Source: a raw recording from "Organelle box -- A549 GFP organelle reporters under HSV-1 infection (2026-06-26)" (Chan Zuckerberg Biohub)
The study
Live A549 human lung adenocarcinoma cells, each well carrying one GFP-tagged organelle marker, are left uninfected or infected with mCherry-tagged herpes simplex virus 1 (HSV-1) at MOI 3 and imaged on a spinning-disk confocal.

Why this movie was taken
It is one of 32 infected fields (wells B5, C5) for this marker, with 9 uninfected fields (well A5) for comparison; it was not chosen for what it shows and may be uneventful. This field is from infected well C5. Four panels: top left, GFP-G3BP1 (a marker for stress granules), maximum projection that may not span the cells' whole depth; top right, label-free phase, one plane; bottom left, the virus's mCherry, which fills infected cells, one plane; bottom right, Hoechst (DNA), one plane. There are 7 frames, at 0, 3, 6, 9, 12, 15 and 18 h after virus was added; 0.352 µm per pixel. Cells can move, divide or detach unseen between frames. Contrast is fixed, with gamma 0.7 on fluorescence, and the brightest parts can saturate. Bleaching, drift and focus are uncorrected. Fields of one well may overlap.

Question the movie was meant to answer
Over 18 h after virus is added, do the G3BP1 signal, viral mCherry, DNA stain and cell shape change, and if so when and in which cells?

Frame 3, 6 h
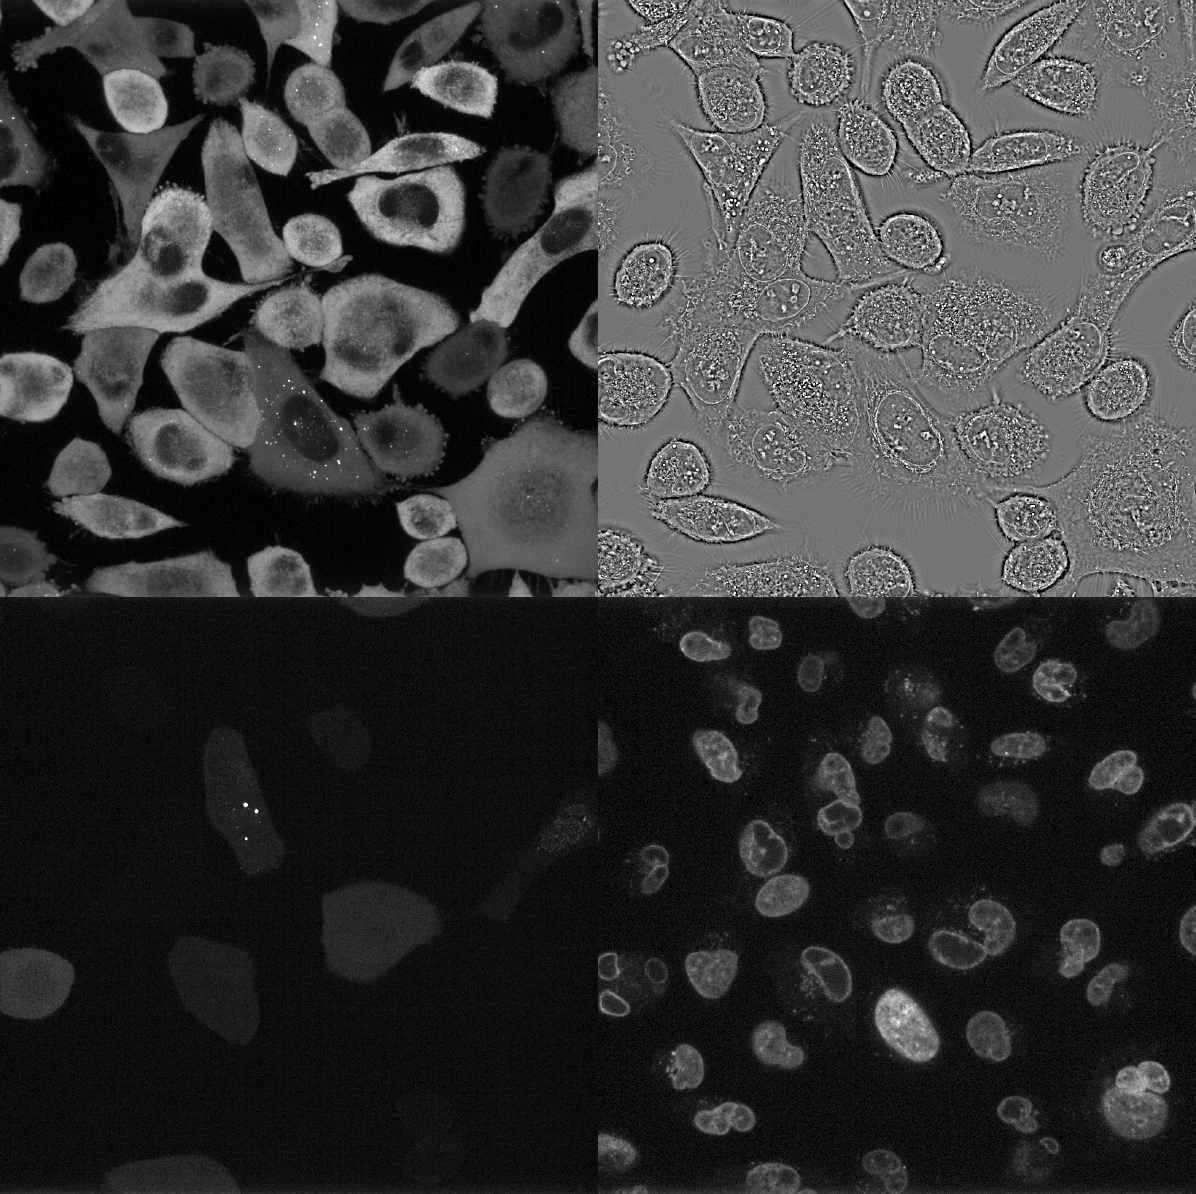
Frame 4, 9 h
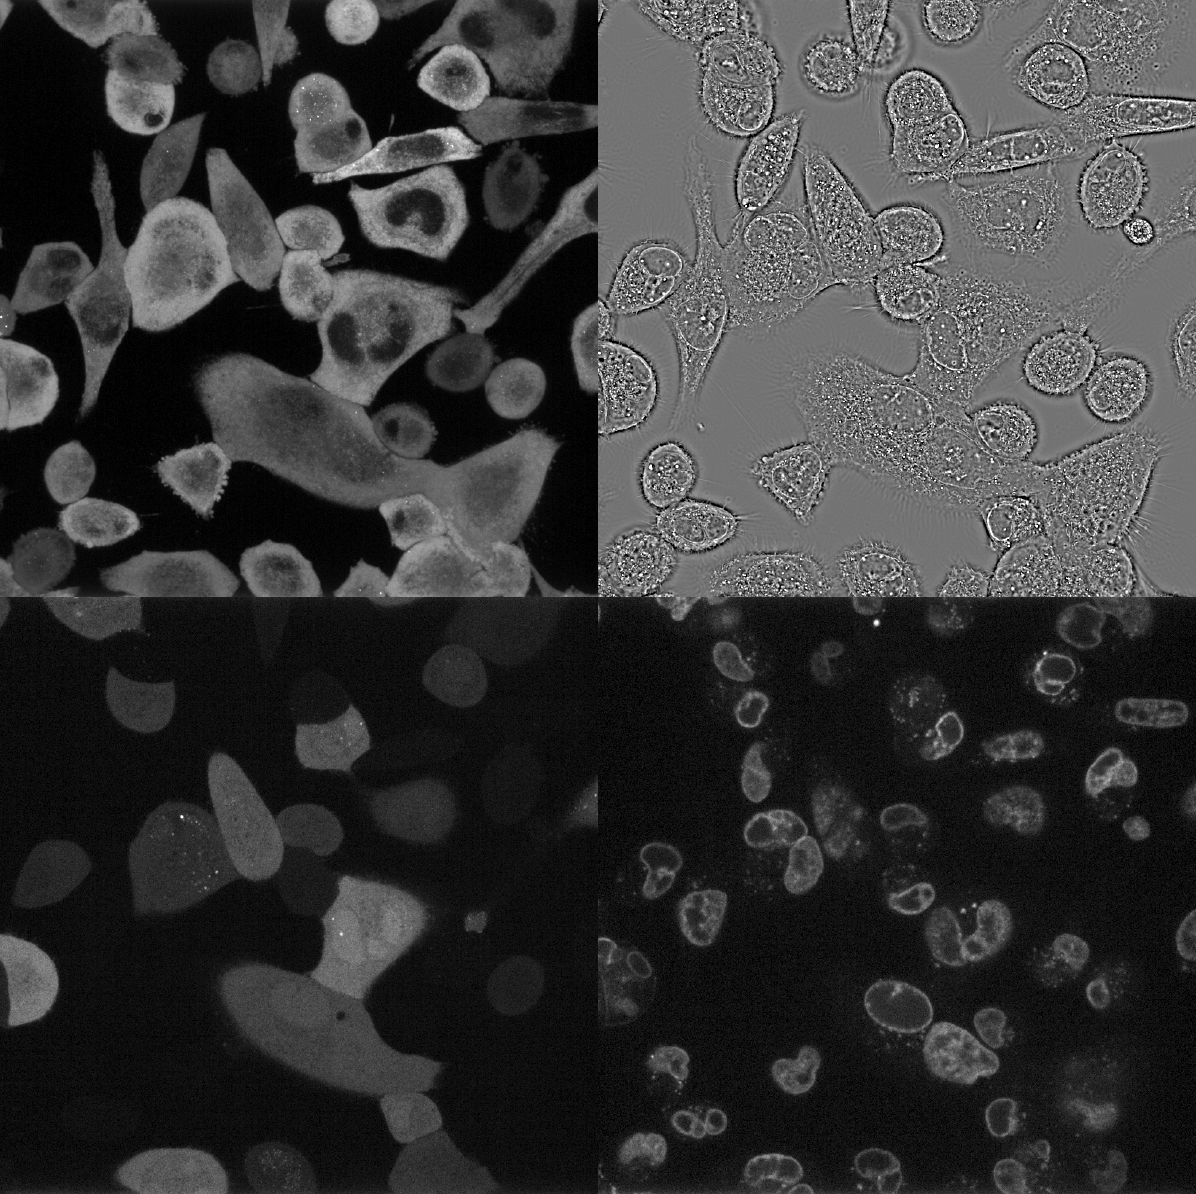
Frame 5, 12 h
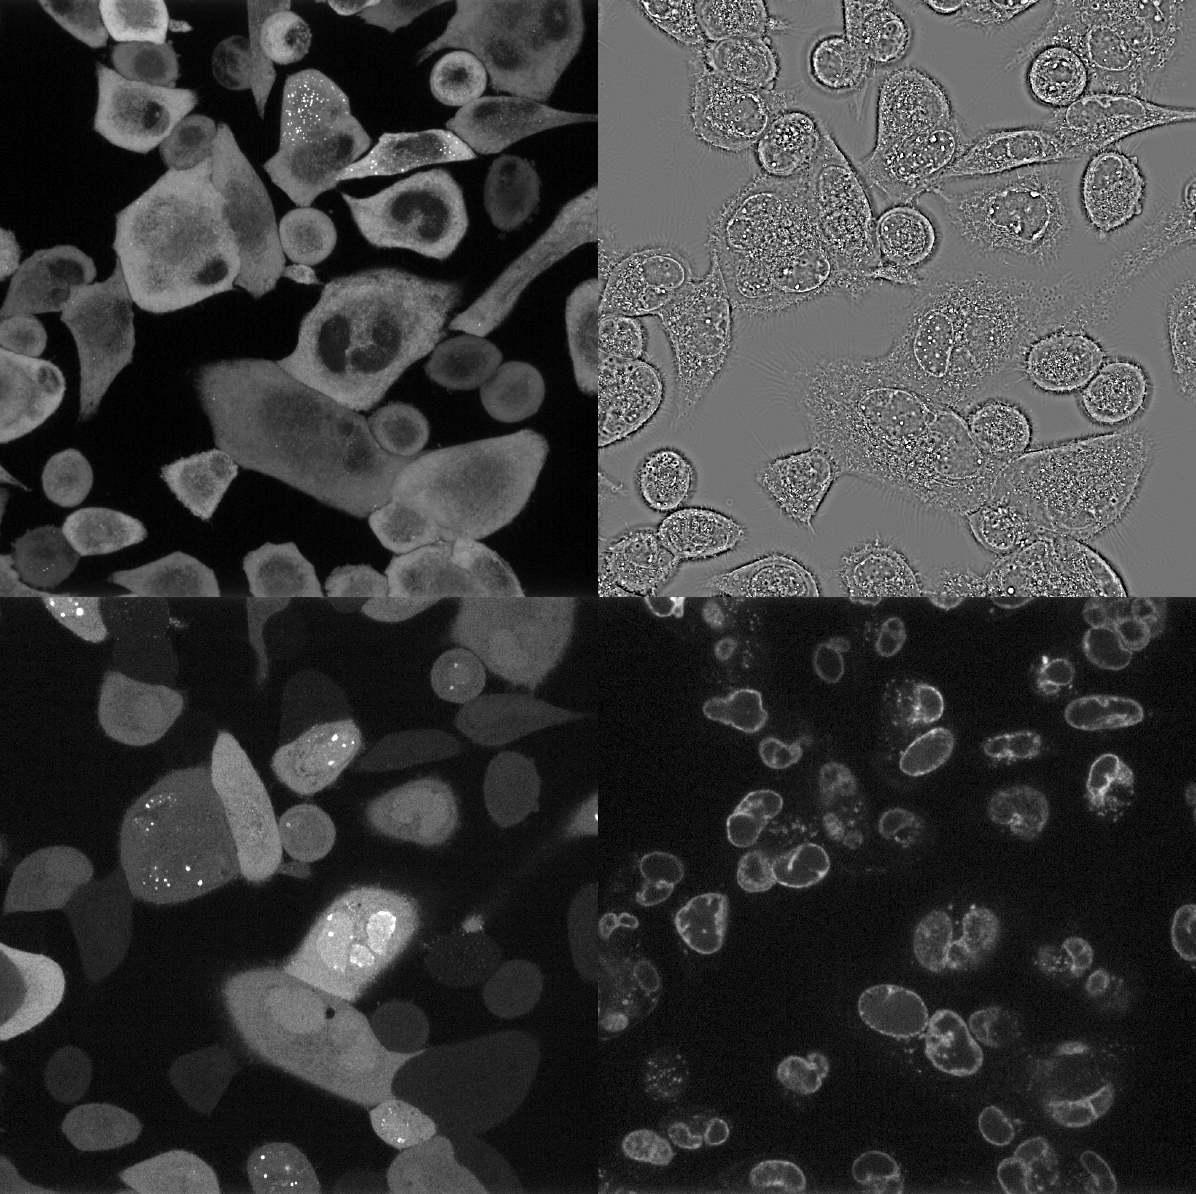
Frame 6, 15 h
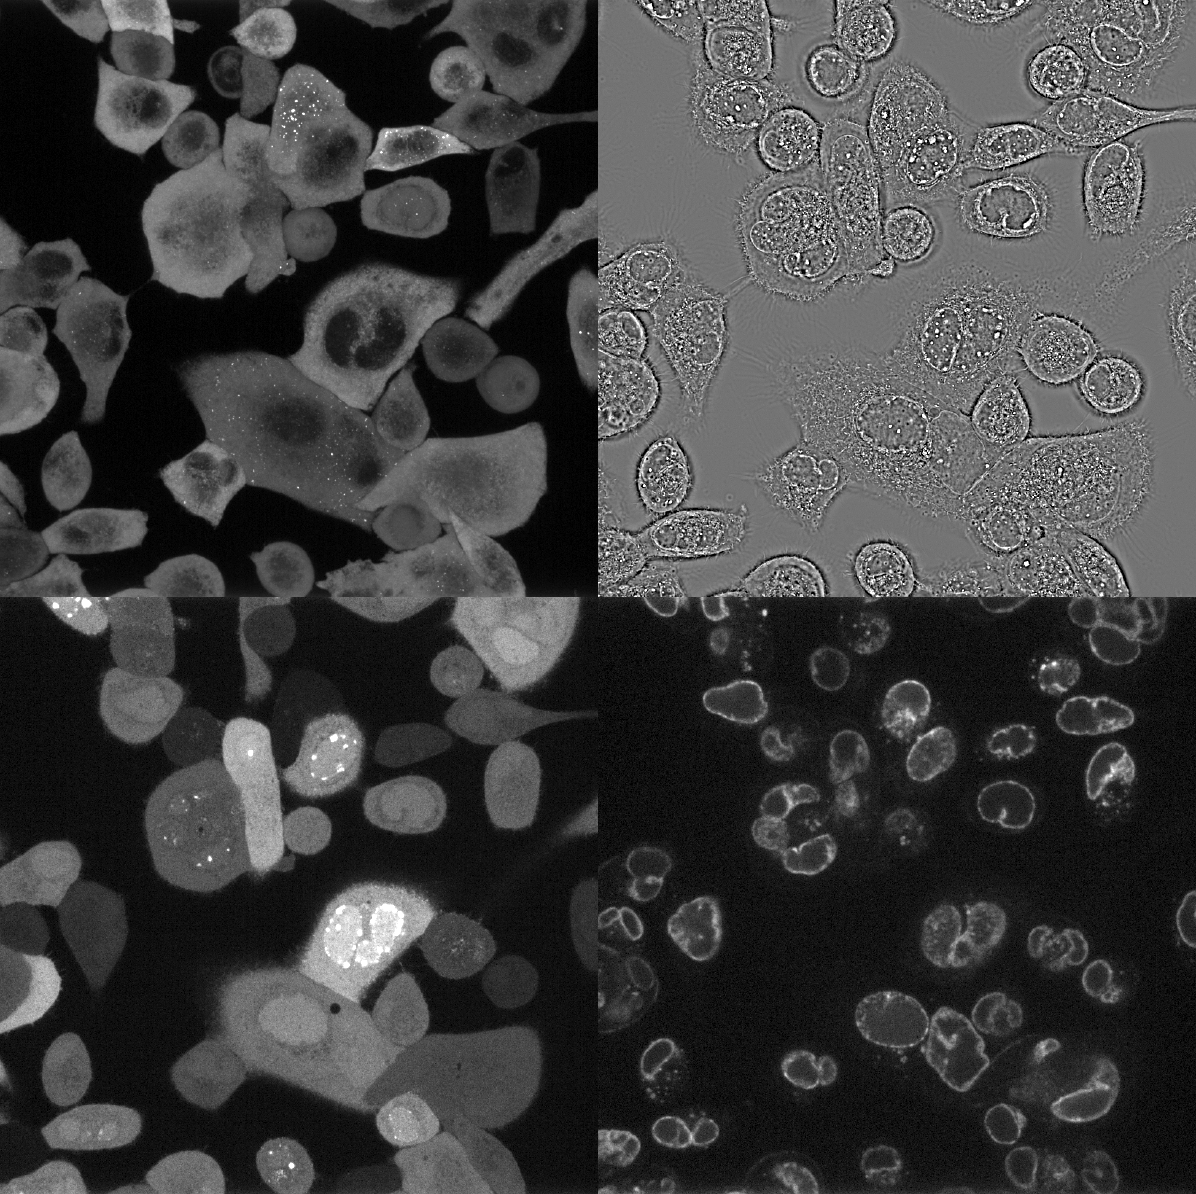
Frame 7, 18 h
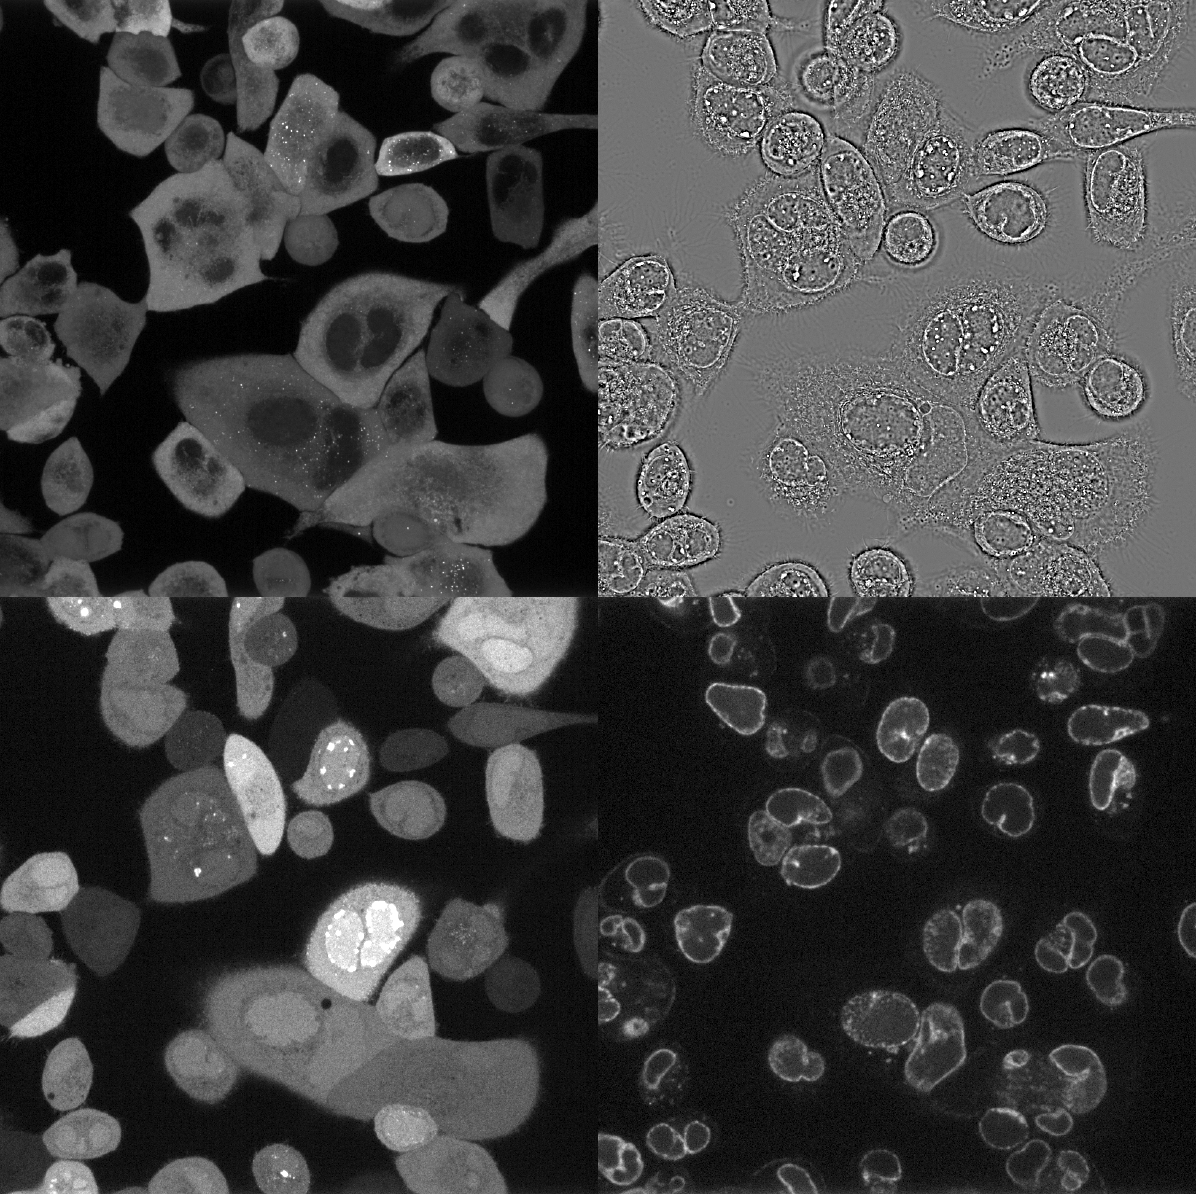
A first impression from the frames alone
A hollow-nucleus infected cell stays about ten-fold dimmer in mCherry while full of G3BP1 granules. Seen: specks at 9 h grow to dozens of bright granules by 12 h and persist to 18 h. Its nucleus is hollow with a chromatin rim from 12 h, yet mCherry remains about ten-fold below that of a touching neighbour, which has nearly smooth G3BP1. Known: stress granules accompany stalled initiation, and HSV-1 replication marginates chromatin. Inference: viral DNA replication may go ahead while translation is restricted. Low viral dose, a late start, or promoter-specific differences in the reporter could also explain it.

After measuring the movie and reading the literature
Granule-filled infected cell makes little viral reporter
One herpes-infected lung cell filled with stress-granule-like dots and gained a hollow-looking nucleus while its viral reporter levelled off about 15 times below that of the cell touching it; across four fields, granule-bearing cells were mostly reporter-negative at 9-12 h (22 of 25 cell views), but by 18 h only 12 of 23 were below their field's median.

What decides the first reader's idea, translation and viral DNA in the same cell, was not measured and cannot be from this movie. What could be tested, whether foci mark low output among reporter-positive cells, came out weak at 15 h (n 14, p 0.04), negative at 18 h (n 22, p 0.16) and was untestable at 9-12 h (3 cells).

The sighting itself holds for one cell. It carries many G3BP1 foci and its mCherry goes 11.6, 26.2, 28.8, 30.3 from 9 to 18 h while the touching smooth cell goes 178, 375, 479, 494: a 14- to 17-fold gap, unsaturated. Foci are visible at 6 h and number about 29 at 12 and 15 h. Its nucleus gains a rim not seen in 304 uninfected nuclear measurements, though at 15 and 18 h it is less hollow than its field's median. Of 15 cells equally dim at 12 h it ended lowest, yet spreading hides a continued 1.56-fold rise in mCherry x area, and its relative rise matches its neighbour's.

In four infected fields, granular cells were mostly reporter-negative: 16 of 17 at 9 h and 6 of 8 at 12 h, against 106 of 221 and 57 of 256 other cells. The result survives removal of the target and changed cut-offs, and uninfected fields show no such ranking. By 18 h only 1 of 23 granular cells was reporter-negative and 12 of 23 were below their field's median. Foci therefore go with cells not yet expressing the reporter; they do not reliably mark lasting restriction. One other cell (field_C_5_9, same well) resembles the target.

Could the imaging produce this? GFP is a projection and mCherry and Hoechst single planes, so foci can be projected over another cell; that is why a second match was withdrawn. For the target it is unlikely: foci fill the dim territory in frames 4 to 7. Focus and rounding do affect nuclear hollowness and area, and 3 h spacing hides intermediate events. No averaging or excerpting creates the contrast between neighbours.

Nearest opened paper: PMC13431489, with G3BP1 puncta and lower OPP labelling in HSV-1-infected cells. PMC4810271 says wild-type strains usually lack granules; PMC4450067 offers ICP8 as a blocker. What is left is the per-cell timing of foci and reporter in A549. Best reading: late or low expression with foci (inferred, about 65%); translation arrest uncoupled from replication is possible but unsupported (about 15%).

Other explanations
1) Translation restricted by eIF2alpha signalling (PKR or PERK) while viral DNA replication proceeds (first reader's idea): about 15%. For: foci, rimmed nucleus, plateau, one similar cell in field_C_5_9, and published low OPP labelling in HSV-1-infected granule-positive cells. Against: among reporter-positive cells the link is weak (15 h n 14, rank 0.37, p 0.04) or absent (18 h n 22, rank 0.44, p 0.16; 9-12 h only 3 cells, too few to test); two granular objects in the same field are bright at 18 h (322 and 263); mCherry x area keeps rising. Translation and viral DNA were not measured. 2) Reporter-specific effect (promoter, mRNA decay): about 10%, untestable; the record does not name the promoter. 3) Measurement artefact (overlap, focus, mis-assignment): about 5%; see full report. The remaining ~5% is other causes. Separately, the foci may not be canonical stress granules (RNA-decay bodies or condensates of a tagged protein): only one marker exists. Margination is not proof of viral DNA replication: reporter-negative cells in infected wells also drift up (median rim 0.68 at 3 h, 0.88 at 12 h).

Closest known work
Nearest: PMC13431489 (opened). HT1080 GFP-G3BP1 cells, HSV-1 MOI 1: infection, not UV-inactivated virus, gives G3BP1 puncta, and lower OPP incorporation correlates with them (text and caption of Fig. 2C-E suggest this; figure not seen); STING/PERK dependent. Same: G3BP1 foci in a minority of HSV-1-infected cells, with a translation read-out. Differs: 24-36 h, no per-cell viral reporter or paired nucleus. Left as new: the per-cell pairing of foci with reporter and its timing in A549, with no mechanism. PMC4810271 (review, opened): no granule accumulation with HSV-1 F or KOS, spontaneous late granules with vhs-defective virus. PMC4450067 (opened): ICP8 binds G3BP and blocks granules, which could explain smooth strong expressers. PMC6570482 (opened): extreme single-cell variability, antiviral programme in rare low-expressing cells; no match for granules in the passages read. PMC9327678 (opened): no granule-like PABPC1 foci with vhs-GFP virus despite PKR phosphorylation. Abstracts only: PMC5676043, PMC5138200, PMC5671993 (variable onset and genome number), PMC5378911 (chromatin margination), PMC13426940 (adenovirus mutants, distinct granules).

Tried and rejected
Two looser granule detectors mostly marked cytoplasmic texture, also in controls, and were discarded for a strict one. Even that finds spots in controls (5-23 per 100,000 cell pixels at 6-18 h, against 11-51 infected), so field totals are not evidence. Its threshold was chosen by eye; a check shows the 9-12 h result survives cut-offs of 4, 5 and 8 and a density criterion. My first ranking broke ties arbitrarily; a check corrected it and slightly weakened some values. At 18 h a density criterion gives rank 0.28 (n 8, p 0.016) while counts give none (n 23, p 0.14), so 18 h is not settled. The association with G3BP1 level was small (GFP 274 against 251 at 9 h). Of the first report's two close matches, one was withdrawn (overlap). Cells recur across frames and fields of a well may overlap, so p values are approximate. One granular cell in field_B_5_3 remained granular 9-18 h and gained mCherry only by 18 h.

